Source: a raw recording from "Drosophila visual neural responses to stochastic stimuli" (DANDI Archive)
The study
The authors image neurons of the fly's motion-detection circuit by two-photon microscopy during visual stimulation. They manipulate single cell types, mostly through ion channel expression, to ask how input timing relates to the speed tuning of the direction-selective cells T4 (light edges) and T5 (dark edges).

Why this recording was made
It is one of many, not chosen for what it shows, and may be uneventful. The optic lobe of a living female fly is filmed; T4 and T5 carry GCaMP6f (brighter when calcium rises; 930 nm excitation). Tetanus toxin blocks synaptic output of the amacrine cell CT1, an inhibitory input to T4. Left: fluorescence, fixed contrast. Right: dF/F against each pixel's 25th percentile, from -26% (black) to +380% (white), dim pixels damped. The clip covers 0 to 59.69 s in 195 frames, about 0.31 s apart, each averaging 4 raw frames, so faster changes are blurred. It is only raw frames 1-780 of 12762. Times assume 13 Hz (the series header says 3 Hz, taken as an error). Stimulus identity and times and the scale are not stored; orientation may be rotated or mirrored. Stored frames appear motion-corrected, so black margins and jumps can occur; stripes or uniform flicker are probably stray stimulus light. No bleaching correction.

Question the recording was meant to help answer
How do T4 and T5 respond to visual stimuli when CT1 output is blocked?

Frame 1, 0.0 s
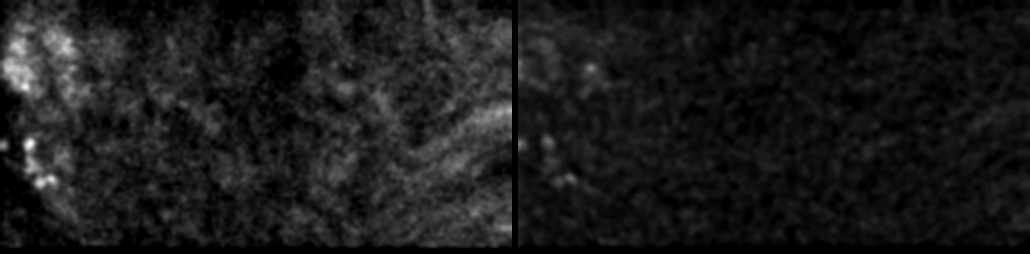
T4 and T5 are at or near resting calcium across most of this field: dF/F is close to baseline almost everywhere, with only a few small spots modestly raised among the bright clusters at one edge. Those clusters are probably groups of strongly labelled cell bodies or neurites, while the faint parallel bands at the opposite edge may be layered neuropil, perhaps lobula plate, or bundled fibres. One frame cannot settle the anatomy, and resting GCaMP6f brightness reflects expression and labelled membrane as well as calcium.

From other work, T4 dendrites collect light-edge signals in the medulla and T5 dendrites collect dark-edge signals in the lobula. Each cell compares inputs from neighbouring points in visual space that arrive with different timing, and its axon ends in one of four lobula plate layers according to preferred direction. CT1, a single giant GABAergic amacrine cell whose terminals act as independent local units, contacts the null side of both T4 and T5 dendrites [PMC7069908], where it should help suppress motion in the non-preferred direction. T4 shares that inhibition with Mi4 and C3, whereas CT1 is the only inhibitory columnar input to T5 [PMC6338461].

Here tetanus toxin should stop vesicle release from CT1, leaving T4 with its other inhibitory inputs and T5 with mainly excitatory columnar drive. The experiment asks whether T4 and T5 calcium responses then change in size, selectivity or speed tuning. This frame shows no widespread response yet.

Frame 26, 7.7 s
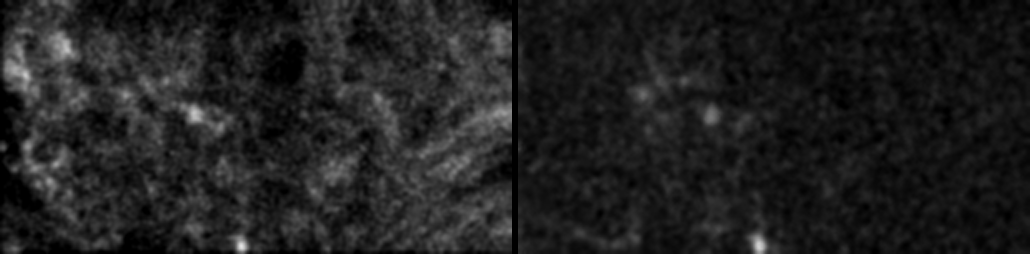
Small groups of T4/T5 processes take brief turns at raising calcium while most of the field stays near baseline. From 0.6 to 1.2 s one bright cluster at the edge and a mid-field patch are active, the patch split into short streaks that could be several neurites or line-by-line sampling of movement. Both have faded by 2.5 s, leaving a weak strip between them. After a near-silent spell, two of the parallel bands at the opposite edge rise from 5.5 s, peak around 5.8 s and are already fading at 6.5 s. An oblique neurite beside the bands then brightens at 6.8–7.1 s, together at first with a small site near the edge clusters. It is back near baseline by 7.7 s, when spots light up mid-field and, most strongly, at the field margin.

Such scattered, short activity fits cells with small receptive fields driven locally, probably by visual input reaching different points of the map, though spontaneous activity is possible. Losing CT1 output has evidently not produced field-wide, sustained calcium here. The small edge spots at 0.0 s dimmed within about a second, so part of their brightness was probably a decaying calcium signal, in neurites or terminals more likely than cell bodies.

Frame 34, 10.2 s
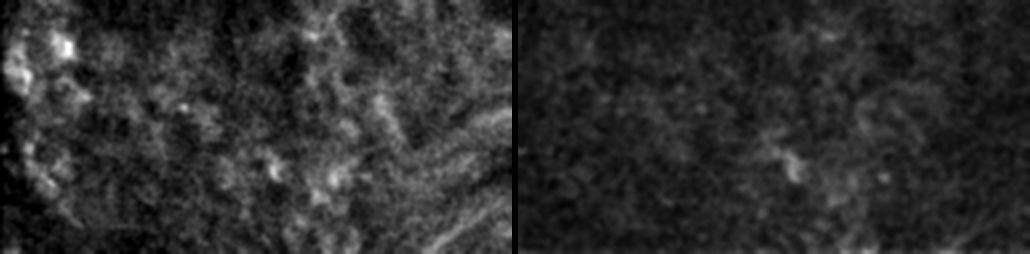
T4/T5 processes let their last calcium signals decay, go quiet, and then a broader set switches on. The mid-field and margin spots of 7.7 s are weaker at 8.0 s and gone by 8.6 s, as expected if input stopped and calcium was cleared, with GCaMP6f's own decay adding to the tail.

One punctum near the parallel bands behaves differently: it appears at 8.6 s, dips around 9.2 s and is still raised at 10.2 s. That outlasts a single brief transient, so one small neurite or bouton is probably driven repeatedly or steadily.

Between 9.8 and 10.2 s a short, bent mid-field process brightens, with a weaker, patchy rise around it and toward the bands. Near-simultaneous onset in many processes suggests a shared visual input reaching many columns, though a slight focus shift could add to the diffuse part. Without stimulus times or a control with CT1 intact, it cannot be credited to lost inhibition.

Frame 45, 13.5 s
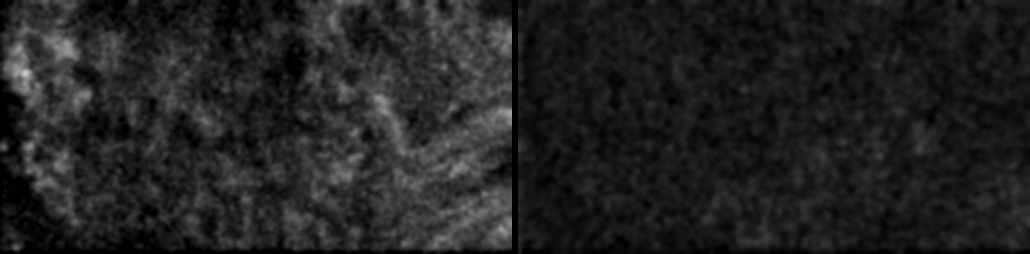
T4/T5 processes pass through a burst of activity in which different local groups take turns, and by 13.5 s the whole field is quiet. As the bent mid-field process fades, the oblique neurite beside the bands rises at 10.5 s and the edge clusters are clearest at 11.1 s. By 11.7 s the burst is at its widest: a patch beyond those clusters, a row along the margin and a weaker group by the bands together raise calcium over about a fifth of the field. A more compact and much stronger mid-field group builds from 12.0 to 12.3 s. That group includes the bent process, so the same site was driven again after about 2 s. A ring at the margin also lights up, perhaps a cell body with a calcium-poor nucleus or looped neurites.

This shifting order, with no single clear sweep, suggests local visual drive reaching different columns, and makes the one shared onset proposed at 10.2 s less likely. The mid-field signal is diffuse by 12.9 s, consistent with calcium clearance and GCaMP6f decay. Even the long-active punctum then goes dark, so drive probably paused everywhere. Without CT1 output, T4/T5 calcium still returns to baseline.

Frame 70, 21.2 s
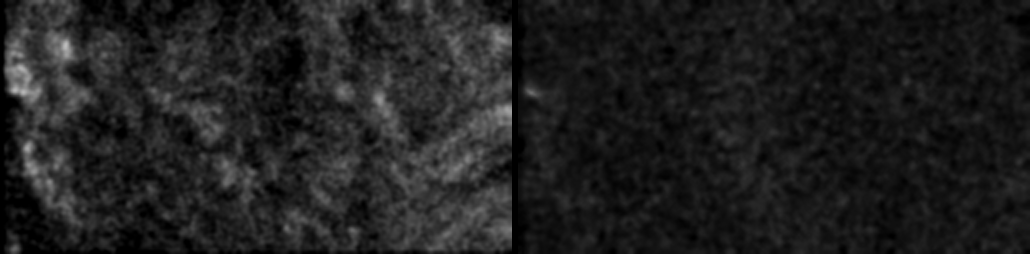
T4/T5 processes go through another round of activity, this time including a broader, slower response beside the parallel bands. By 14.8 s a small branched group near the edge clusters and a punctum by the bands are active. Both have faded by 16.0 s, when calcium is raised across a diffuse patch surrounding the oblique neurite next to the bands. That patch is still weakly raised at 17.2 s, as two or three compact spots on the edge-cluster side of mid-field become the strongest signals; neurites there rise again at 18.2 s.

The diffuse patch probably sums many fine, overlapping neurites whose neighbouring columns share input, while the compact spots suggest strong drive to a few larger processes or boutons. A focus shift could contribute, but the edge clusters do not brighten alongside the patch, favouring local calcium.

Activity is low from 18.8 to 20.0 s, then the bent mid-field process of 10.2 and 12.3 s responds briefly again with its neighbours at 20.6 s. It has recovered by 21.2 s, again without CT1 output. The lone margin spot at 21.2 s may be a new transient, or tissue displaced at the shifting image border.

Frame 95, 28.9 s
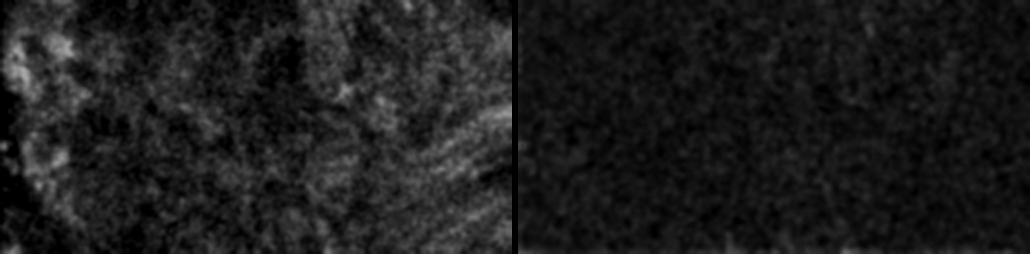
T4/T5 processes run through two separate rounds of activity, using largely different sites, and return to baseline by 28.9 s. From 21.8 s calcium is raised in a thin neurite entering from the margin beside the bands, and at 22.5 s also in a patch at the opposite margin. By 23.7 s the neurite shows a fork with bead-like spots beyond it, while a mid-field group on the edge-cluster side is also active. That group overlaps the sites that rose at 18.2 s; it is not the bent process of 10.2 s. As the fork fades, a tall strip of neurites directly beyond it carries the strongest signal at 24.0–24.3 s. The fork could be one branching cell or neighbouring neurites converging, and the handover to the strip fits input moving on to neighbouring columns.

Both groups are nearly silent at 25.2 s. A short beaded neurite beside the bands then rises and stays active from 25.5 to 26.8 s, joined at 26.2–27.1 s by a cluster between the earlier groups and short processes elsewhere, while the earlier mid-field group stays dark. Such selective recruitment suggests that different T4/T5 cells are driven by position, direction or contrast polarity, even without CT1 output, though it does not measure their selectivity. The 21.2 s margin spot had gone by 22.5 s, leaving its origin unresolved.

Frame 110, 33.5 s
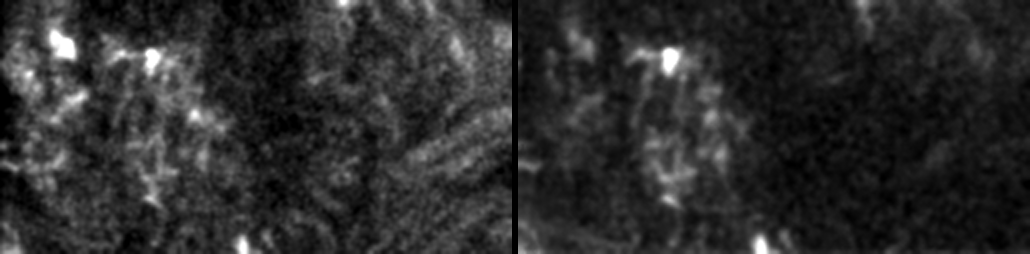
T4/T5 processes leave the quiet spell with a brief local response, then a slower one that builds for more than two seconds. A row of spots beside the edge clusters leads at 29.8 s. A short mid-field process at the site active at 23.7 s joins at 30.2 s and one neurite in the parallel bands at 30.5 s. The mid-field process has largely faded by 31.4 s, while the band neurite outlasts it and declines by 32.6 s. Its neighbours stay dim, so drive reaches some fibres of the bundle and not others.

A compact mid-field knob turns on at 30.8 s, then strengthens sharply at 32.3–32.6 s, when a mesh of fine branches below and beside it also becomes active and spreads until 33.5 s. This is far slower than signal spread along a neurite, so visual input probably recruits neighbouring columns in turn, or keeps driving the same cells. Edge clusters also brighten, perhaps partly from a focus shift. A pair of margin spots rises from 31.1 s, and the brighter one, which lies where the margin spot fired at 7.7 s, stays near the display limit. That suggests sustained drive to a site that can be driven repeatedly; lost CT1 inhibition could contribute, but no control is shown.

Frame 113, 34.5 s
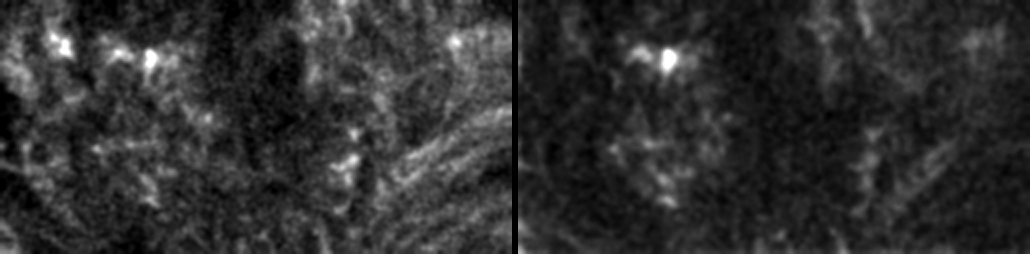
T4/T5 activity shifts from the mid-field mesh to processes nearer the parallel bands, in steps of a few hundred milliseconds. As the mesh and edge clusters fade at 33.8 s, calcium jumps in a neurite entering from the margin, with a diffuse rise in the surrounding tissue. A band neurite climbs more slowly and is clearest at 34.2 s. By 34.5 s the marginal neurite and diffuse patch are falling, and a new row of spots appears between them and the bands.

This staggered order suggests visual drive reaching different columns or differently tuned cells in turn, though the map orientation is unknown. A whole-field focus shift explains it poorly, because the mid-field knob stays bright and the sites peak at different times.

The knob has now been active for nearly four seconds, the last two at or near the display limit, longer than GCaMP6f decay alone should allow, so its drive probably continues. The margin spot, by contrast, fades by 34.2 s, so its activity was prolonged but finite.

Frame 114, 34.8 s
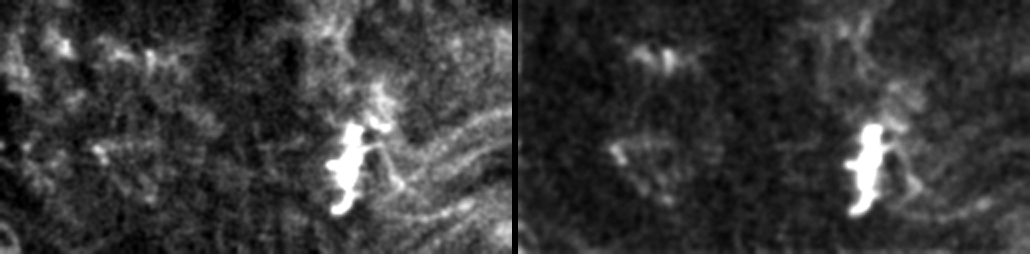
One T4/T5 arbor between the marginal neurite and the parallel bands now fires strongly over a longer stretch of neurite than any single process earlier in this clip. The row of spots at 34.5 s, whose positions match, has become one continuous process with short side twigs within about 0.3 s. Those spots were therefore probably the beginning of this response rather than separate sites, though tightly packed neighbours could also merge at saturation. Its dF/F is at the display limit of +380%, as the mid-field knob and marginal neurite also were in the last two seconds, so their peaks cannot be ranked; the arbor stands out because about six times more of it is at that limit.

Such a steep, local rise probably reflects strong excitation opening voltage-gated calcium channels. A thin, bent neurite seems to join the arbor and is only weakly raised, perhaps because it has less calcium entry or lies partly out of focus. The bands change slightly, so tissue may have shifted, but that would not explain so large a local gain.

The mid-field knob is dimmer, suggesting that its prolonged drive is ending. Lost CT1 inhibition could enlarge the arbor's response, but so could a well-matched stimulus.

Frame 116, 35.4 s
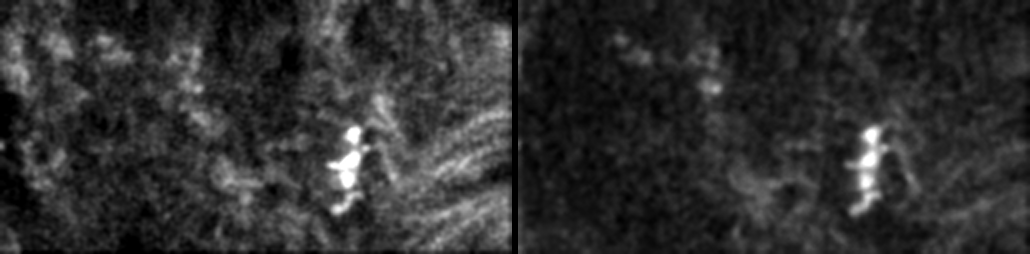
The strongly driven T4/T5 arbor holds its calcium for about 0.3 s and then begins to clear it. It is still at the display limit at 35.1 s, but by 35.4 s it has resolved into three compact swellings, with dimmer links, a side twig and a hooked branch at one end. This pace fits drive that has ended or weakened, with GCaMP6f's decay setting part of the tail, although saturation hides when the fall began.

The swellings may be boutons, with more calcium entry or slower clearance than the thin links, whose small volume also weakens their measured signal. Such beading would suit an axon terminal, but does not prove one. The bent neurite fades too, consistent with its belonging to the same cell.

The mid-field knob's long response has ended. Meanwhile a faint curved patch between it and the arbor, and spots beyond the edge clusters, rise by 35.4 s, so drive has probably moved to other columns. Even this largest response starts to recover without CT1 output.

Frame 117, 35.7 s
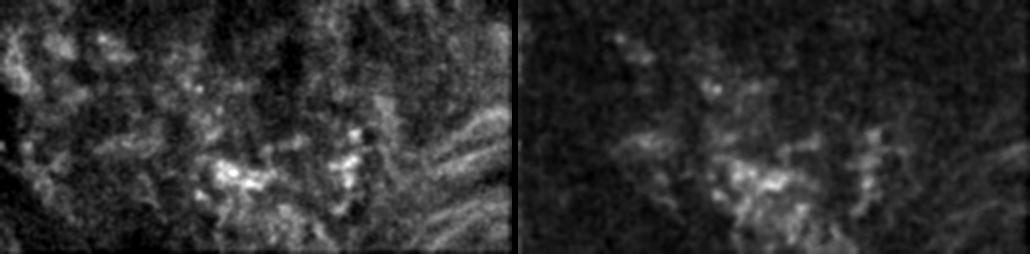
T4/T5 activity passes from the strongly driven arbor back to mid-field processes. The arbor drops from the display limit to a modest dF/F within about 0.3 s. A fall this steep suggests its drive has stopped, leaving calcium clearance and GCaMP6f decay, though a slight tissue shift may exaggerate it. The swellings lose more signal than the hooked branch and no longer dominate, which argues against the slower clearance I suggested at 35.4 s; greater calcium entry or larger volume explains them better.

The curved patch that was faint at 35.4 s now holds several bright spots within a diffuse rise, and a short neurite above it and a separate patch on its far side also gain calcium. So many neurites are probably recruited together, each more weakly than the arbor was. This reverses the mid-field-to-band order of 33.5–34.8 s, fitting varied local visual input better than one steady sweep.

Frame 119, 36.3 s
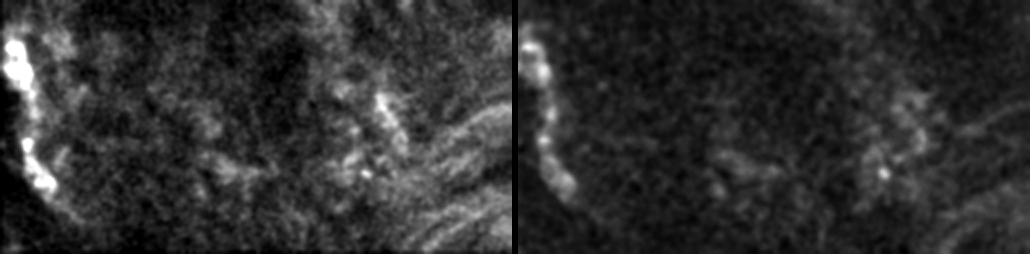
T4/T5 activity leaves the mid-field and appears almost together at the two sides of the field, most strongly in a beaded strand along the tissue border at the edge clusters. Both ends of the strand brighten slightly at 36.0 s; by 36.3 s they are intense and joined by thinner, knotted links. The two ends starting together argues against slow spread from one end, so this is probably one neurite depolarised along its length or a row of neighbours sharing input. A focus shift could add signal, but the strand's parts were already visible in place. The links suggest that at least some edge-cluster labelling is neurites, although the upper swelling's dimmer centre could also mark a cell body.

The mid-field patch contracts at 36.0 s and fades by 36.3 s, while the strongly driven arbor has lost nearly all its calcium by 36.0 s. A punctum and the oblique neurite beside the bands then rise. Such distant sites responding together fit input reaching separate columns, or differently tuned cells.

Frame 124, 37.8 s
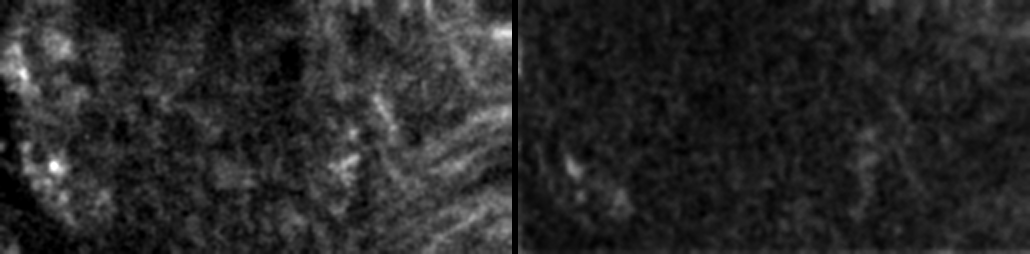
The T4/T5 processes in the beaded strand reach their strongest calcium at 36.6 s and then recover within about a second. The lower part still gains between 36.3 and 36.6 s while the upper part holds. By 36.9 s the upper part has lost most of its signal, whereas the lower part stays clearly raised until it weakens at 37.2 s and is gone by 37.5 s. This uneven decay weakens the single-neurite reading at 36.3 s and favours neighbouring cells whose shared input ended at slightly different times, although compartments of one cell could also differ.

Beside the bands, the punctum fades by 36.6 s, and modest calcium then appears in thin processes: a line with a hooked lower end at 36.9–37.2 s, and a short curved branch by 37.5 s. Drive there is probably weak and moving among neighbours. The oblique neurite stays bright with little dF/F, so much of its brightness is resting label.

At 37.8 s a small spot lights up just inside the strand's lower end, probably a different neurite, though tissue shift could contribute.

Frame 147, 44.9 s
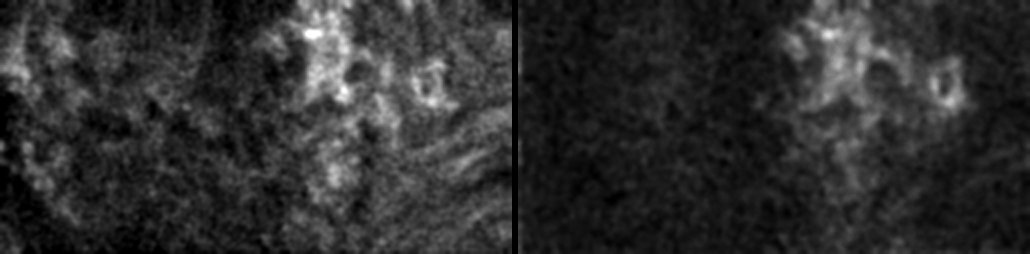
T4/T5 processes give a series of short, local responses, fall nearly silent, then hand activity across the field into one of the largest connected patches of this clip so far. The spot by the strand is gone by 39.1 s, when a diffuse mid-field patch is raised; a compact spot within it peaks at 39.4 s and both fade by 40.3 s. Neurites nearer the edge clusters rise at 40.0 s and again, as two short streaks, at 40.9 s, with faint calcium at the margin above the bands at 40.9–41.2 s. A margin spot fires at 42.5 s at the point where the forked neurite entered at 21.8–23.7 s, and two faint lines converge toward it at 43.4 s.

Next, a mid-field patch brightens at 44.3 s, calcium appears beside the bands at 44.6 s, and by 44.9 s a mesh of neurites between mid-field and bands has jumped while the first patch is dark again. Many neighbouring columns probably share a stronger input, with drive moving across within about 0.6 s. The bands and edge clusters change little or dim, so a focus shift is unlikely to explain it all, though tissue movement may contribute.

The mesh curves around a small dark gap, perhaps an unlabelled profile, while a separate ring beside it could be looped neurites or a cell body with little GCaMP6f in its nucleus. Far regions stay quiet, so recruitment remains regional without CT1 output.

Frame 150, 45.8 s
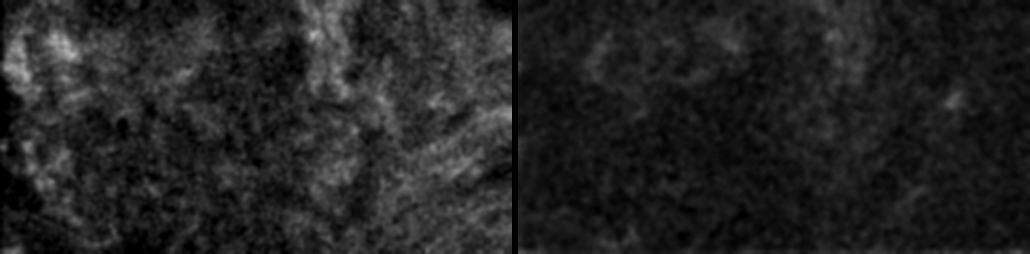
T4/T5 processes in the broad mesh keep shifting their drive for about 0.3 s, then return almost to baseline within another 0.6 s. By 45.2 s the arched processes around the dark gap have lost nearly all their signal, while the core strengthens and calcium rises in neurites below it and in a spot on its mid-field side. Opposite changes this close together suggest that input left the columns nearest the bands as it reached others, though tissue movement could contribute. Core and lower neurites then fade together at 45.5 s, probably because drive has stopped and calcium is being cleared.

The ring loses its upper part first and leaves a spot at its lower end, which favours looped neurites over the cell body I allowed at 44.9 s, unless focus changed. By 45.8 s the core still shows some fluorescence with little dF/F, largely resting label, and faint rises toward the edge clusters may begin the next response. Even this broad recruitment ends promptly without CT1 output.

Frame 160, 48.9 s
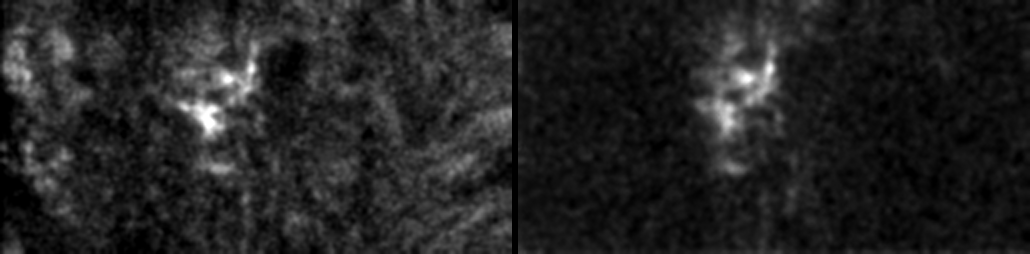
T4/T5 processes give two weak local responses separated by near silence, and then a compact mid-field group switches on strongly. The faint rise near the edge clusters at 45.8 s did begin a small response: it peaks there at 46.2 s, with a faint curved line at the tissue edge, and is gone by 46.5 s. A mid-field spot with a diffuse patch above it rises at 47.4 s and has faded by 48.0 s, when weak calcium appears nearer the bands. All is quiet again at 48.3 s.

By 48.9 s, within about 0.6 s, a bent process beside the large, persistently dark gap in mid-field, a bright swelling and a branched patch below are all intensely active. The branched patch includes the mid-field site active at 23.7 and 30.5 s, so that site has been recruited again with different partners. The edge clusters and bands do not brighten with them, which argues against a focus shift. Several neighbouring neurites probably share a well-matched visual input, though one branching cell could contribute. These sites lie beside the 47.4 s spot rather than on it, so drive has reached different processes. Without CT1 output, recruitment still stays sharply local.

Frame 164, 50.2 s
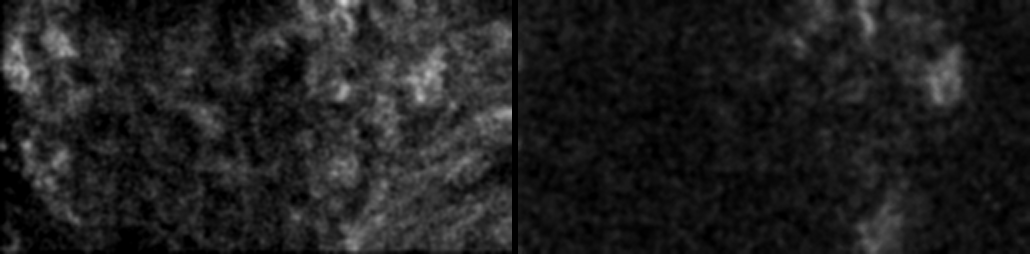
T4/T5 processes in the mid-field group hold their calcium for about 0.3 s, clear most of it by 49.8 s, and then a different set on the band side switches on. At 49.2 s the bent process is already weakening while the bright swelling and lower branches stay active and fainter neurites fill in toward the edge clusters. At 49.5 s an arched patch on that side gains slightly as the swelling and bent process fall, so input probably reached those neurites a little later, rather than one cell simply decaying as a unit. The near-complete loss by 49.8 s suggests that drive stopped, with GCaMP6f decay setting much of the tail.

By 50.2 s a curved neurite at one margin, a compact patch beside the bands and a diffuse patch at the opposite margin rise together. They may be separate columns sharing input or cells of similar tuning. Slight tissue movement could add signal, but the silent edge clusters argue against a uniform brightening. Without CT1 output, activity still ends locally before moving on.

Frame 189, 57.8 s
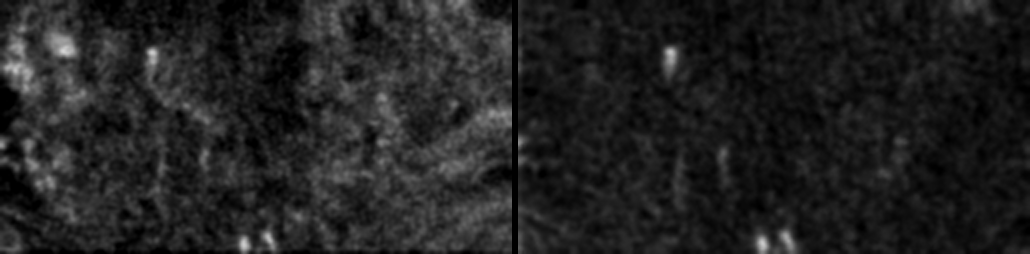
T4/T5 processes widen the 50.2 s response into a regional one, fall silent for about two seconds, and then return as thin, separate responses. At 50.5–50.8 s calcium spreads from the marginal neurite through a mesh between mid-field and bands, and by 51.1 s weak activity reaches the mid-field and one band neurite. Everything has lost its signal by 51.4 s, and only noise-level dF/F remains until 53.2 s, so drive probably paused.

At 53.5–54.2 s one short beaded neurite lights up within the earlier compact patch beside the bands, at the site active at 25.5–26.8 s. The patch therefore probably combined several processes, and this one can be driven without the others. An arched process around the large dark gap follows at 55.4 s. At 55.7–56.3 s a long thin neurite hooks in past the edge clusters and ends in a brighter tuft, with weaker activity in the tissue beside it. Its rise and fall in place, while the rest of the tissue stays put, marks a calcium response in one process, probably an axon or main neurite with its arbor.

A margin spot and a punctum beside the bands peak at 57.2 s. By 57.8 s paired margin spots, two thin, nearly parallel neurites and the mid-field knob are active together. All but one of the thin neurites match sites that responded at 31–34 s, so the same set of processes has been driven again. That favours a returning visual input over chance firing. Without CT1 output, activity remains local.

